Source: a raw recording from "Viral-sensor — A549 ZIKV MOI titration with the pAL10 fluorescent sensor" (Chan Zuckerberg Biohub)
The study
A viral-sensor time-lapse collection of live A549 human lung adenocarcinoma cells carrying a fluorescent Zika-virus sensor, with one uninfected well and wells given Zika virus at MOI 0.2, 1 or 5 (16 fields each).

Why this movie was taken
It is one field of the MOI 1 well (05), one of many recorded for the titration and not chosen for what it shows. Left panel: confocal fluorescence, white = pAL10. From general knowledge, not the record, flavivirus sensors of this kind are anchored in the endoplasmic reticulum and move into the nucleus once cut by the viral protease. Right panel: label-free phase of the same field, one plane. 100 frames, 30 min apart, 0 to 49.5 h after the first frame; time since infection is not recorded. 0.412 µm per pixel. Fluorescence is a projection that may not span the whole cell depth, shown with fixed contrast and gamma 0.7; the brightest parts can saturate. There is no correction for bleaching, drift or focus. Fields of one well may overlap and are not independent replicates.

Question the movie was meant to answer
Do the sensor's brightness and location within cells, and the cells' appearance and number, change over time at this virus dose, and if so when and in which cells?

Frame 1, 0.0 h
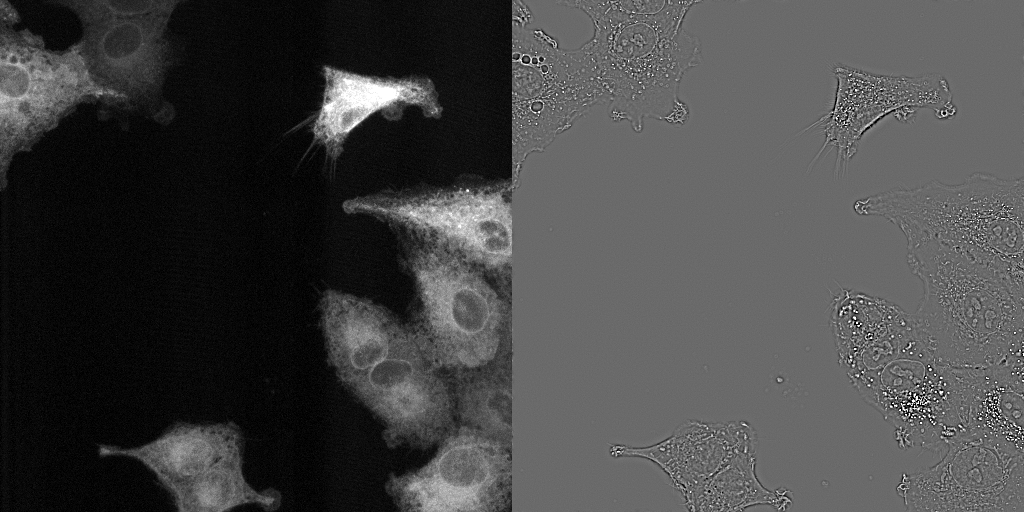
These A549 cells are lung epithelial tumour cells growing sparsely, in small groups with open substrate between them. Each carries pAL10, and sensors of this type are generally tethered to the endoplasmic reticulum (ER), the membrane where Zika translates its polyprotein and builds replication sites. There the viral NS2B-NS3 protease can cut the tether, freeing the fluorescent part to enter the nucleus. Nuclear gain relative to cytoplasm should therefore report protease activity in that cell, while total brightness mostly reflects how much sensor it expresses. At MOI 1, random delivery would be expected to leave some cells without an initial infectious particle, so responses may be staggered.

Most cells now look uncut: pAL10 fills a fine cytoplasmic meshwork and outlines the nuclear envelope, which is continuous with the ER, around darker nuclei. The lower pair is less clear, because its nuclei are about as bright as the cytoplasm; thick, rounded cell bodies in projection could explain that as well as early cleavage. Expression differs greatly between cells, and the isolated bright cell is near saturation. The cells are spread and attached, with ruffled tips, trailing retraction fibres and intact nuclei with nucleoli in phase. Granules and a few vacuoles are present already, so they cannot by themselves be taken as viral damage.

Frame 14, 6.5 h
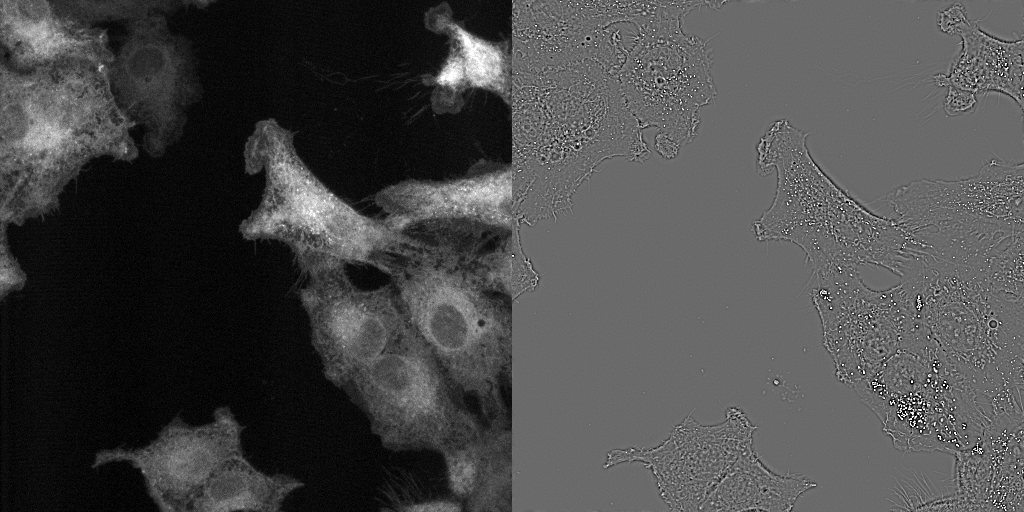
The A549 cells are mainly migrating and reshaping, with no sustained nuclear shift of pAL10 to report protease activity. The large cell on the right has pushed its leading process into open substrate, pulled away from its neighbours and broadened a ruffled front, probably through actin-driven protrusion with rear adhesions releasing. Its nucleus is still dark inside a clear rim at 6.0 h, but at 6.5 h it nearly matches the cytoplasm. One frame cannot separate cleavage from cytoplasm lying over the nucleus as the cell contracts.

A highly expressing cell nearby had two long arms at 4.5–5.0 h. By 5.5 h a rounded body with retraction fibres lies there, joined by a strand to a bright piece at the edge. At 6.0 h the body is smaller and touches a spreading mass, and by 6.5 h one ruffled cell remains. If these are the same cell, it rounded, drew itself along its arm and respread, so this was not death; no chromosomes or separate daughters are resolved.

Cycling is visible elsewhere: a cell at the lower end of the right-hand group rounds at 6.0 h around an irregular dark centre, as expected in mitosis.

In the lower pair, one nucleus is now darker than its surroundings, weakening early cleavage there. The central granular cells stay attached, so their granules have not led to visible damage.

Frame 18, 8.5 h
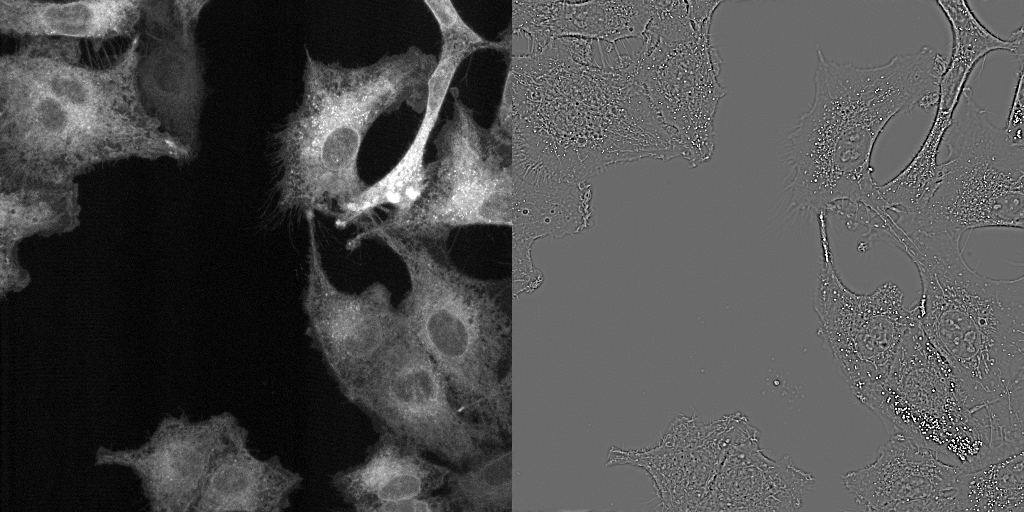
The A549 cells are still remodelling their contacts, and pAL10 gives no sign of sustained cleavage. In the large migrating cell, the nucleus is again darker than the cytoplasm inside a clear rim from 7.0 h onward, so its match at 6.5 h was probably overlying cytoplasm, not protease release. As this cell moves away, the gap beneath it widens. By 8.5 h one broad bridge to the cells below has given way and the other is a thin tether, as expected when traction outpulls adhesion.

The highly expressing neighbour extends a long arm that meets the adjacent cells by about 7.5 h. Its nucleus elongates in the narrow arm but remains dimmer than the cytoplasm. Intense rounded bodies appear near the tip at 8.0 h and persist; they may be clustered ER or sensor, or thick membrane bulges, and do not by themselves indicate infection.

The granular cell gathers its granules toward one edge, yet stays attached. Two dark nuclei are now clear in the upper-left cell, also consistent with uncut sensor.

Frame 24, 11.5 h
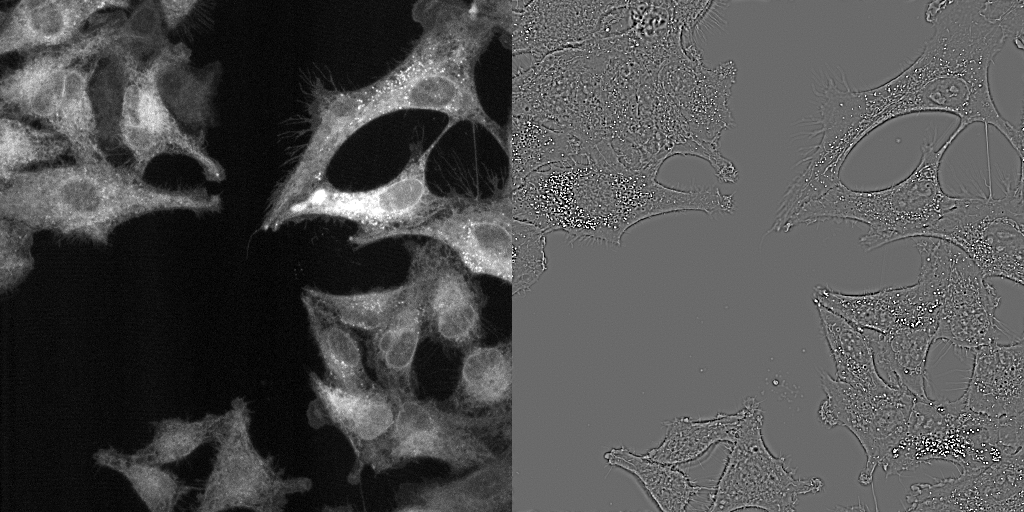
The A549 cells are proliferating: several divide within these 3 h, so the virus dose has not yet stopped cycling here. The central granular cell rounds at 9.0 h, its ER-like pAL10 signal withdrawn around a dark centre, as expected when condensed chromosomes exclude membrane. Two smaller cells replace it by 9.5 h, both apparently inheriting granules, so those granules did not mark a dying cell. Its left and right neighbours and the left cell of the lower pair follow.

The upper-left cell with two nuclei stays rounded through 10.0 h and then yields three small bodies at 10.5–11.0 h. By 11.5 h these have resolved into two cells, each with a pair of nuclei, as expected when a binucleate cell divides abnormally and part of its cytokinesis fails. The dim cell beside it also rounds at 9.5 h and leaves two dim cells by 10.5 h. These divisions create sister pairs whose later behaviour can be compared.

Some daughters' nuclei nearly match their cytoplasm. Nuclear envelope reassembly and thick, unspread bodies could explain this, so it is not yet evidence of cleavage.

The highly expressing cell withdraws its rear arm and keeps a rimmed, dimmer nucleus; its intense bodies disperse by 9.0 h, suggesting transient clustering. The large migrating cell elongates and shows more distinct pAL10 puncta, possibly sensor in vesicles or ER clusters, while its nucleus stays dark.

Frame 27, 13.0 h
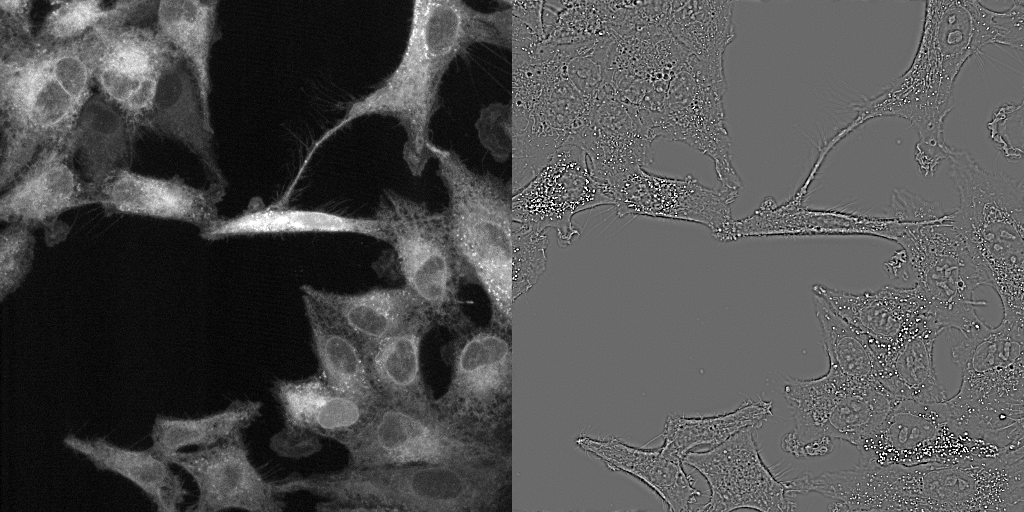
The A549 cells are still cycling and exchanging contacts, and one cell now needs watching for cleavage. The granular cell on the left rounds at 12.0 h, when its pAL10 gathers into a few intense bodies, probably ER clustered during mitosis. Two granular daughters are present by 12.5 h. By 13.0 h one has spread until it touches the highly expressing cell.

That cell shows its intense body again at 11.5–12.0 h and loses it by 12.5 h, supporting reversible clustering. It then stretches into a taut spindle between its neighbours. Its narrowed nucleus nearly matches the cytoplasm, perhaps only through compression. The large migrating cell withdraws, leaving a thin tether, and its nucleus stays dark.

In the lower-right group, several nuclei that had looked cytoplasm-bright are now darker inside clear rims, favouring post-mitotic recovery over cleavage. One cell at the group's edge differs: its nucleus remains about as bright as its cytoplasm. Protease release is possible, but so are thickness and overlap.

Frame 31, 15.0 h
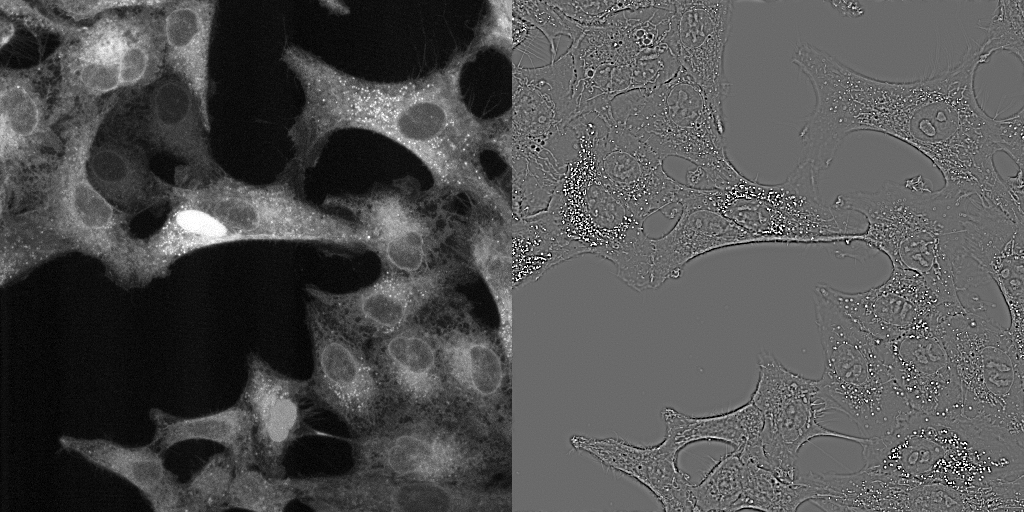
The highly expressing cell now gives the clearest sign so far of pAL10 cleavage. Its nucleus loses its rim, stands out evenly from 13.5 h, and by 15.0 h is near saturation, so its gain may be underestimated, while its cytoplasm dims. This sustained redistribution fits NS2B-NS3 freeing the sensor from the ER for nuclear import, and makes compression alone, suggested at 13.0 h, unlikely. The granular cell pressed against it keeps a darker nucleus, as expected if cleavage depends on each cell's own infection.

The suspect cell at the edge of the lower-right group also keeps a nucleus brighter than its cytoplasm for 2 h while migrating to the lower cells, strengthening the case for cleavage there. Both cells remain attached and motile, so sensor release precedes any visible damage.

Most other nuclei stay dark. The large cell retracts its tether, respreads and gains puncta without nuclear entry. One lower cell rounds at 13.5 h, and two small cells lie there by 15.0 h, probably daughters, so cycling continues.

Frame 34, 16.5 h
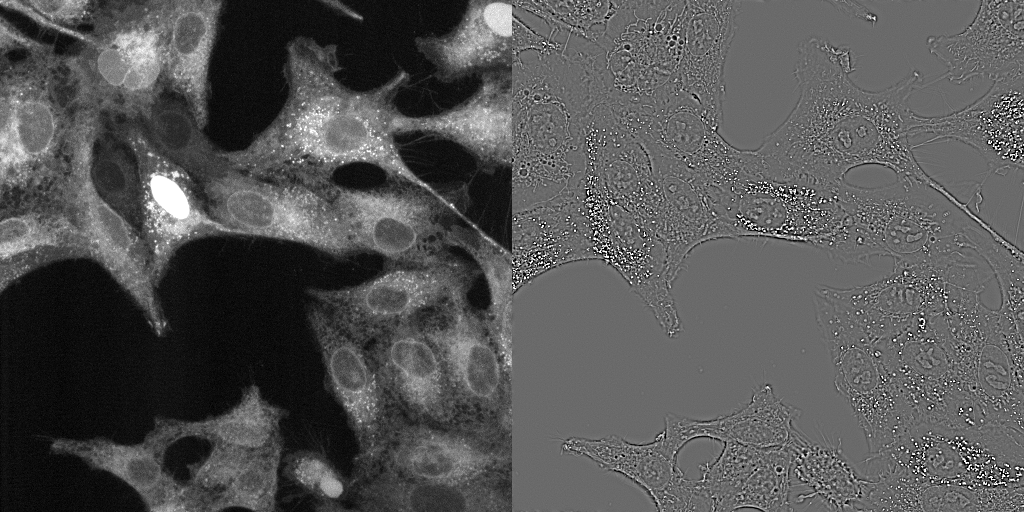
PAL10 stays nuclear in the highly expressing cell, so its earlier shift was not a passing shape effect. The nucleus remains saturated, so further gain cannot be read, while the cell draws its body into a compact form with puncta clustered around the nucleus. It stays attached by a thin strand along its granular neighbour, whose nucleus remains dim inside its rim.

A new responder appears in the upper-left cell, one of the two binucleate sisters born at about 11 h. Both of its nuclei lose their rims at 16.0–16.5 h and fill evenly, reaching about 1.4 times the surrounding cytoplasm, although the bright ER mass beside them partly hides the change. Its sister at the far left still has a rimmed nucleus.

The suspect lower cell also keeps a nucleus brighter than its cytoplasm as it slides along its group, then pulls away and contracts by 16.5 h, leaving retraction fibres. An intact, bright nucleus argues against mitosis; motility or early damage could explain the contraction. Another cell with a bright nucleus enters at the upper-right edge by 16.0 h, probably already cleaved.

The large punctate cell migrates toward the granular cell, trailing a thin tail, and its nucleus brightens toward cytoplasmic level. This may only be thickening: a neighbour below matched similarly at 15.5–16.0 h, then regained a dark, rimmed nucleus.

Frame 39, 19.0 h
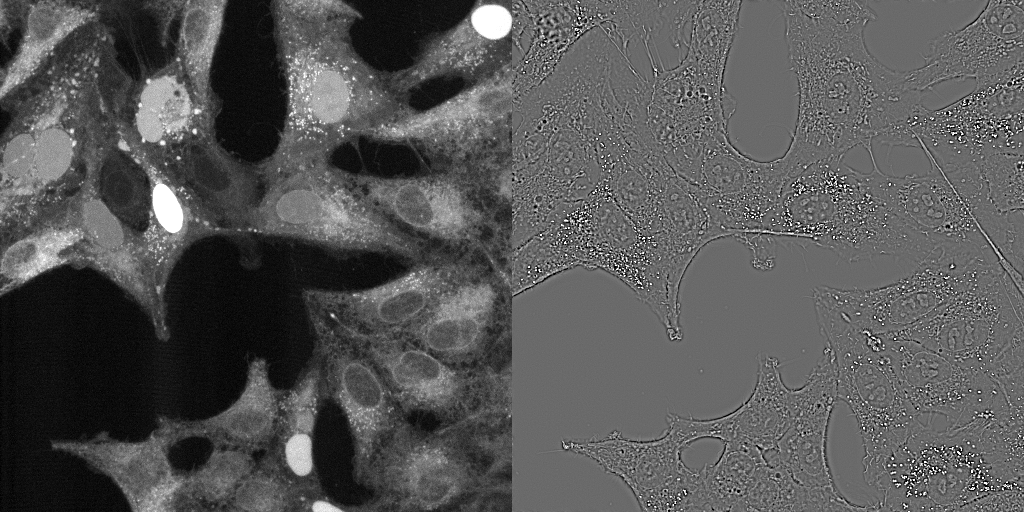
Protease release of pAL10 now appears to be spreading through the upper group, with several A549 cells crossing the threshold within about 2 h. The large punctate cell's nucleus loses its rim and exceeds the cytoplasm from about 18.0 h, becoming sharp by 18.5–19.0 h while the cell stays spread, so the thickening suggested at 16.5 h now looks unlikely. The upper-left pair of nuclei, already filling at 16.5 h, keeps brightening, and the far-left pair follows, evenly filled from 17.5 h and clearly brighter than its surroundings by 19.0 h. The granular cells on either side of the highly expressing cell gain more weakly by 19.0 h, probably at an earlier stage.

This timing follows descent. The upper-left and far-left cells are sisters from the abnormal division at 9–11.5 h, and the two granular cells are sisters from the division at 12.0–12.5 h; each pair crosses within about 2 h. Infection of the mother cell before division would explain that, as would a shared cell state, so these responders are not independent infections.

Two dim cells touching the saturated nucleus and most of the lower-right group keep dark nuclei, so contact alone does not trigger release.

The suspect lower cell respreads with its nucleus still bright, making motility the better explanation for its contraction. Responding cells remain attached, without visible lysis.

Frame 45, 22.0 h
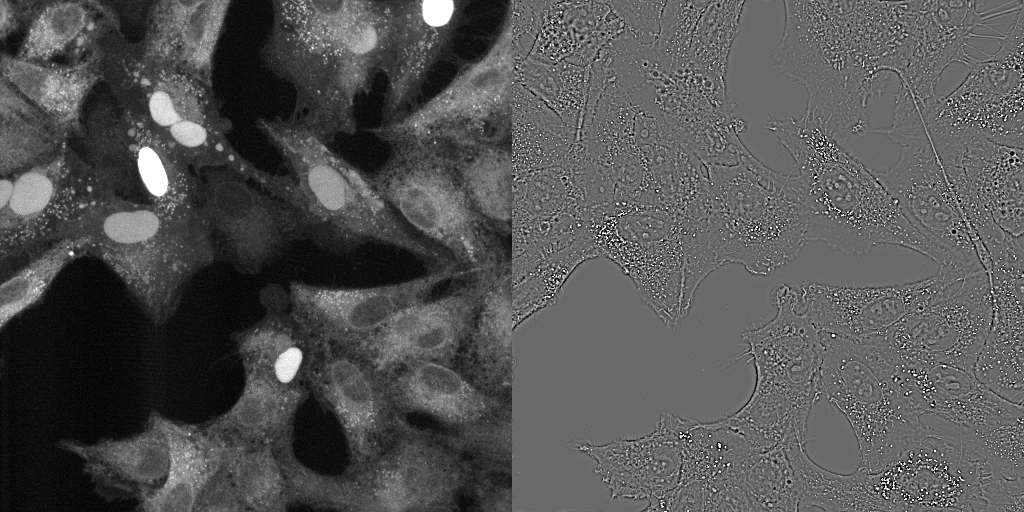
PAL10 release is deepening in cells that had already begun responding rather than recruiting many new ones. Both granular cells, weak at 19.0 h, now have nuclei clearly brighter than their cytoplasm; the right one changes gradually through the interval while its cytoplasmic signal dims, as expected if protease keeps freeing ER-held sensor for nuclear import. This supports the early-stage reading.

The upper-left cell's two nuclei brighten and press against a rounded, textured perinuclear mass. In other work, Zika replication compartments made from ER converge beside the nucleus (PMC10754076), and in A549 cells they cluster on one side of it (PMC13288479). Such a mass could press on the nuclei here, but no viral or ER marker shows this, and the vacuole-like bodies nearby in phase were already present before release.

The dim cell between these responders keeps a dark, rimmed nucleus while spreading a broad lamella into open substrate, and most lower-right cells also look uncut. Contact still does not predict release within hours. The punctate cell migrates away and detaches from the right granular cell, and the suspect lower cell advances along its group. Responders therefore remain attached and motile, with no visible lysis.

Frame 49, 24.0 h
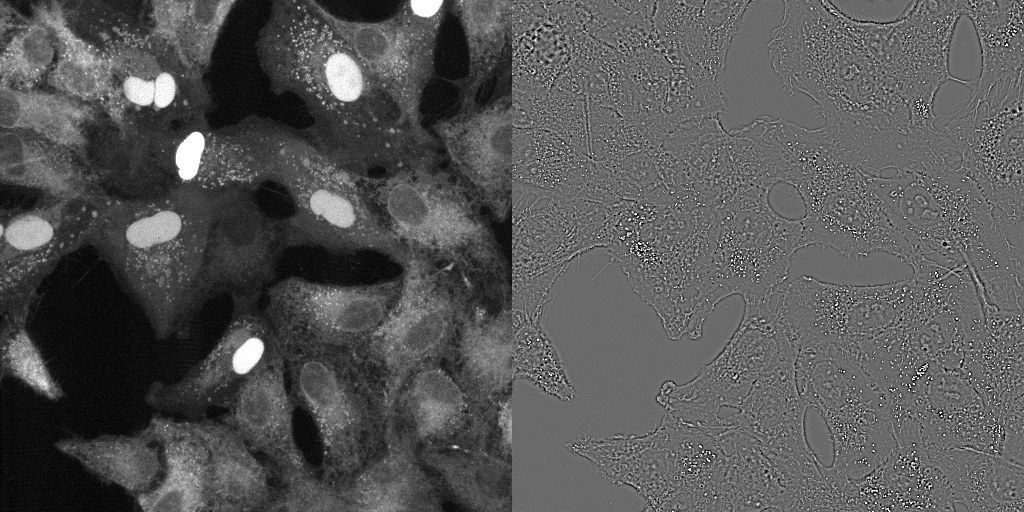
PAL10 release is now rising fastest in the punctate cell at the top of the upper group. Its nucleus, only modestly above cytoplasm at 22.0 h, nears saturation by about 23.5 h, too lasting for a thickness effect. The upper-left pair also brightens further.

Responding cells now share a pattern: the reticular cytoplasmic signal is faint, while discrete puncta cluster on one side of the nucleus. The puncta may be sensor in vesicles or condensed ER that resists cleavage or import. Both granular cells' nuclei become notched, and the highly expressing cell's nucleus becomes irregular, consistent with perinuclear remodelling deforming nuclei, though migration could do this too.

The highly expressing cell shifts toward the right granular cell, while the suspect lower cell extends a lamella into open substrate. At the left, a cell with no clear nuclear gain pulls away, its tether gone by 24.0 h. The dim cell and most lower-right cells keep dark nuclei, and no responder visibly lyses.

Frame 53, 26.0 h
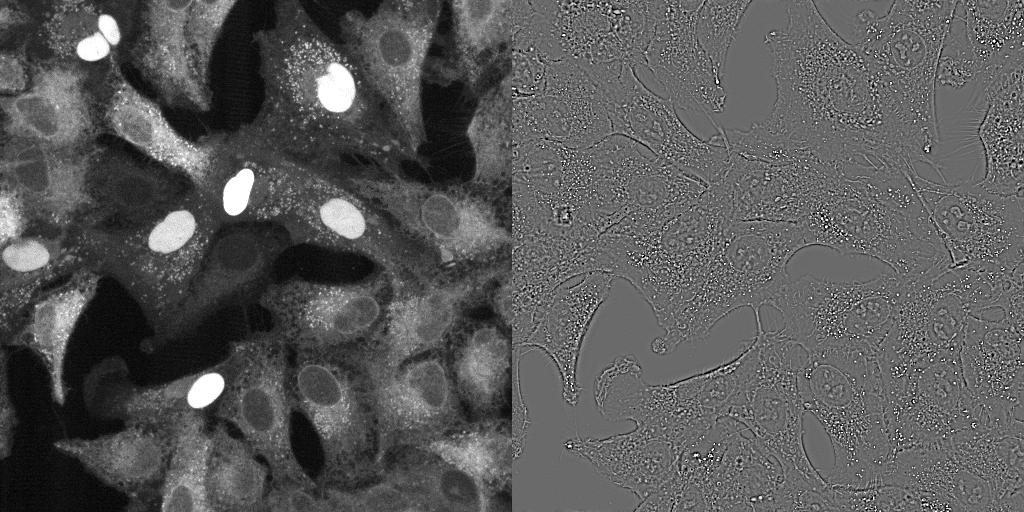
Protease release looks sustained in the cells that already responded, with no clear new responder joining them in these 2 h. The top punctate cell shows the main change: its saturated nucleus develops a deep notch by 26.0 h, facing a perinuclear zone ringed by puncta. Remodelled ER pressing on the nucleus could cause this. The suspect lower cell also holds a rounded, faintly labelled mass against its nucleus. By contrast, both granular cells' notched nuclei become smoother ovals, so nuclear deformation is partly reversible and not a simple measure of infection stage.

Apparently uncut cells move in among responders. A brightly expressing spindle with a dark, rimmed nucleus reaches the highly expressing cell by 25.5 h, while the detached left cell respreads and sends a ruffled arm toward the far-left responder. The dim cell also extends into open substrate, its nucleus still dark. The suspect cell withdraws its lamella, then rebuilds a ruffled one by 26.0 h, so sensor release still coexists with active motility and no visible lysis.

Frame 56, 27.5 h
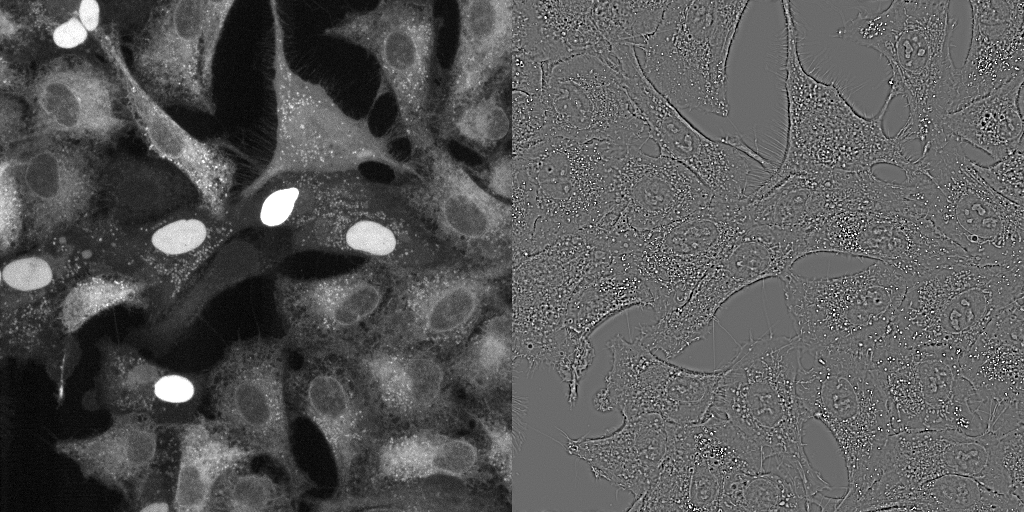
The top punctate responder abruptly loses its nuclear pAL10 store. Its notched nucleus is mottled and slightly dimmer at 27.0 h. By 27.5 h no bright nucleus remains: pAL10 fills the cytoplasm evenly, well above its earlier level, while the puncta persist. Soluble, already cleaved sensor has therefore probably escaped through an opened nuclear envelope, not returned to the ER, and the plasma membrane still retains it. The cell also contracts into a taut triangle, leaving retraction fibres. Mitotic entry would explain both changes, but no condensed chromosomes are resolved; envelope failure early in virus-induced death is the alternative. Rounding and daughters, or leakage, should separate them.

At the right edge, an apparently uncut cell rounds at 26.5 h and two smaller cells occupy the area afterwards, probably daughters, so division continues.

The highly expressing cell's nucleus stays saturated but grows a pointed tip. The dim cell's nucleus now matches or slightly exceeds its cytoplasm as it elongates, possibly early cleavage. Most lower-right nuclei stay dark.

